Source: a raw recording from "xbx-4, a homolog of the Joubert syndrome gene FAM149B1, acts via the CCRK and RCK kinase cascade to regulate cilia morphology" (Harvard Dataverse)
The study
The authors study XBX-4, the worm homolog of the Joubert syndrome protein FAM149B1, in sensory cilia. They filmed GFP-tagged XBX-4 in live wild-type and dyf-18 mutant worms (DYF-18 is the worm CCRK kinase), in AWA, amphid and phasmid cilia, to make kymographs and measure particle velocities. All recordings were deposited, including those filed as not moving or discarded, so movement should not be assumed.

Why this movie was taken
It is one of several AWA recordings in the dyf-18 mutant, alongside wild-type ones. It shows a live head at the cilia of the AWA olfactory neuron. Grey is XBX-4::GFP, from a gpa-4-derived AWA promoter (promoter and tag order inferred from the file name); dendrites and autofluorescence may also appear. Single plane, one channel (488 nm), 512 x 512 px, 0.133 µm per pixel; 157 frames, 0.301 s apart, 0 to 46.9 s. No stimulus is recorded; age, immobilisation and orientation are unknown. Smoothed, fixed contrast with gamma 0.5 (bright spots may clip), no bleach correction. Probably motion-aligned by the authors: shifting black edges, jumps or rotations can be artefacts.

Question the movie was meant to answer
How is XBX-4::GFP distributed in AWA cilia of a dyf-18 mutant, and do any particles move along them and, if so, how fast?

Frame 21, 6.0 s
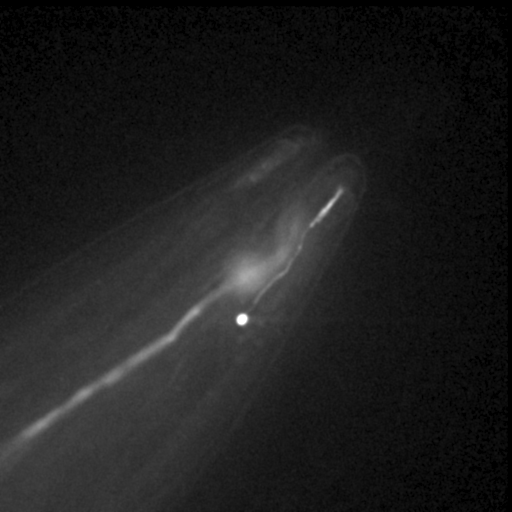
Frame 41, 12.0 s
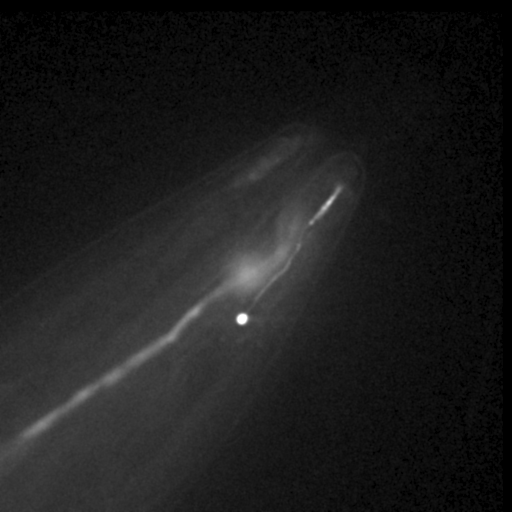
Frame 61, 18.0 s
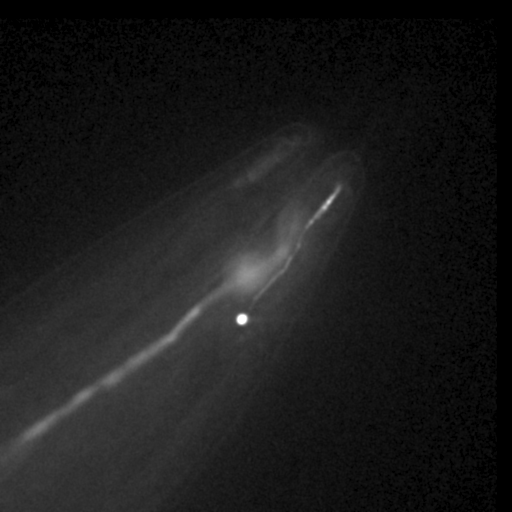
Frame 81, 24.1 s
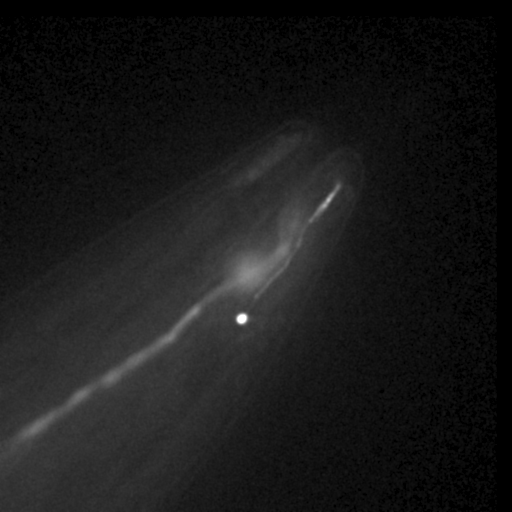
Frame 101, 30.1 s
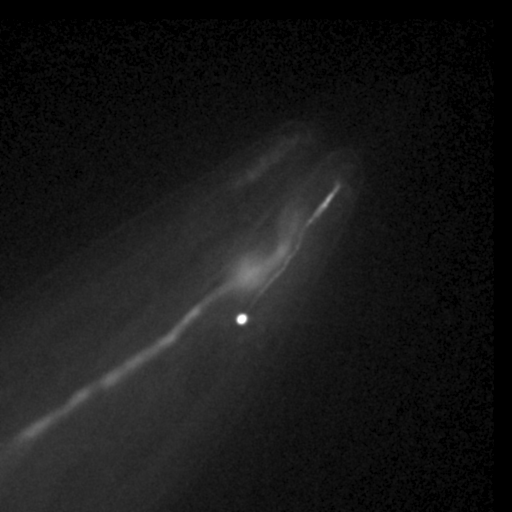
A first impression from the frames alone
The runs are fast for kinesin, which conflicts with reading them as outward transport in a folded cilium. Frames: runs move at roughly 1.6 to 2.2 µm/s. Established: the background to the notes puts dynein-driven worm trains near 1.7 µm/s, while kinesin-II and OSM-3 in amphid channel cilia are generally slower than 2 µm/s. Inference: speed favours dynein-driven return from a tip at the nose, but the summary cites another dyf-18 recording whose looped shape favours outward movement here. If the cilium is folded, outward trains would be unusually fast, perhaps through altered motor use without DYF-18; if not, XBX-4 rides mainly return trains. Either outcome is informative.

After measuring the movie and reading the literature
Fast one-way ciliary traffic in dyf-18 worms
In one worm lacking the kinase DYF-18, XBX-4 particles run backwards from the nose along a thin process at about 2 µm/s; comparison with two other mutant worms suggests, without proving, that these are outward runs in a folded cilium.

What could not be tested comes first. No movie has a marker for the ciliary base, so in 0 of 3 usable dyf-18 worms is the direction of transport shown directly, and no movie identifies the motor.

Cilia are built by trains carried outward by kinesins and back by dynein. The first reader saw XBX-4::GFP leave the bright pool at the nose and run backwards along a thin process at 1.6-2.2 µm/s, and noted that this suits dynein although the shape might be a folded cilium.

The runs are real. Ten of 13 candidates were tracked; they average 1.99 µm/s, 9 of 10 at 1.91-2.07. Four of the ten individually exceed every shuffled control. The signal is absent beside the process, and the fixed bright ball stays within a pixel.

Two other dyf-18 worms help with direction. In dyf-18_002 trains move at 0.7 µm/s for 16 µm, round a hook at the nose, then reach 1.7-1.8 as they head posteriorly; in dyf-18_026 they go from 0.4 at a bright bulb to mostly 1.0-1.3. Slow then fast suits outward transport, kinesin-II yielding to OSM-3 (established knowledge); published dynein trains keep about 1.7 µm/s (PMC5331336). Opposing runs in dyf-18_002 that beat every shuffle are 2 of 12, at 3.0 and 2.6. I infer, at about 70%, that the 2 µm/s runs are outward.

Several results do not fit neatly. The defocused arm gave a weak signal in the nose-to-base sense. dyf-18_026 never sustains 2 µm/s, and its strongest opposing run is 1.6. The main movie's own opposing streaks are not secure. Some outward bins in wild-type 046 reach 2.0, so no dyf-18-specific effect is claimed.

Could the data handling produce it? Each movie is one plane, so tilt lowers speeds. Tilt could explain the rise from 1.4 to 2.0 over a few micrometres here. It cannot easily explain 0.7 to 1.8 in dyf-18_002: that needs about 67 degrees of tilt sustained over 16 µm in focus (inference). Averaging three raw frames there does not alter slopes. My temporal filter favours fast over slow movement, so slow runs may be undercounted. Frame interval is a mean from the log.

The source paper was unavailable, but its dataset includes velocity measurements. Acceleration outward is known. What remains possibly new is outward speed near 2 µm/s in this mutant, contrary to the title of a DYF-5 paper I could not open.

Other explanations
1. Dynein-driven return from a tip at the nose, about 25%. For: 2.0 is close to the published 1.7, nose-distal is the ordinary layout, weak nose-to-base signal in the arm. Against: the dominant trains of 2 of 2 usable sister mutants run at 0.4-0.9 µm/s over the first 8-16 µm, and opposing runs in 002 are faster. 2. Drift, alignment or noise as the source of the runs, <2%: fixed ball, off-path controls, shuffles. 3. Dendritic transport, about 3%: the process is not the visible dendrite; a dendrite path did score 1.50 at +2.2 µm/s (towards the nose) against three shuffles to 1.12, so dendritic movement of similar speed is not excluded. 4. Within the outward reading, OSM-3 running fast because of temperature, cilium length or AWA cell type rather than loss of DYF-18: cannot be separated, and wild-type 046 has some outward bins at 1.5-2.0.

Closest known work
Nearest opened: PMC5331336 (passages), IFT dynein in wild-type C. elegans cilia at a roughly constant 1.7 µm/s, slowing in the transition zone. Same transport system; no XBX-4, AWA or dyf-18. Left as new, if polarity is right: outward XBX-4 trains near 2 µm/s late in a folded dyf-18 AWA cilium (1 movie, a second at 1.7-1.8). PMC9391949 (opened): DYF-18 and DYF-5 limit AWA cilium elongation and promote branching; no speeds. PMC11593760 (passages): AWA IFT measured only in the proximal stalk. PMC11217292, PMC12158429 (passages): OSM-3 and dyf-5 mutants; no faster-than-normal IFT in what was read. PMC13126320 (passages): xbx-4 behaviour, no transport. Not opened: Burghoorn 2007, whose title (reference list) says loss of DYF-5 reduces kinesin speed, the opposite direction; Yi 2018 (title only; search 38 did not find it), the likeliest place for dyf-18 speeds; Maurya 2019; PMC12020746 and PMC2063699 (not available).

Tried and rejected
Results against or not for the reading: defocused arm 1.20 at -2.0 (nose to base; shuffles 0.96-1.03); straight link from arm to pool 1.58 at +3.0 and 1.46 at -1.2 (shuffles to 1.22), no single direction, and this path overlaps the pool; dendrite 1.50 at +2.2 (shuffles to 1.12); only three shuffles each. My first report called arm and link unresolved noise; they are weakly above it but ambiguous. dyf-18_026 has non-monotonic speeds and its best opposing run is only 1.6 µm/s. Wild-type 046 outward bins range 0.7-2.0 (2.4 and 3.5 in a second branch), 045 is mostly inward near its base. Opposing runs in the main movie not secure. Background subtraction with side bands dropped for artefacts; dyf-18_040 rejected for jumps.

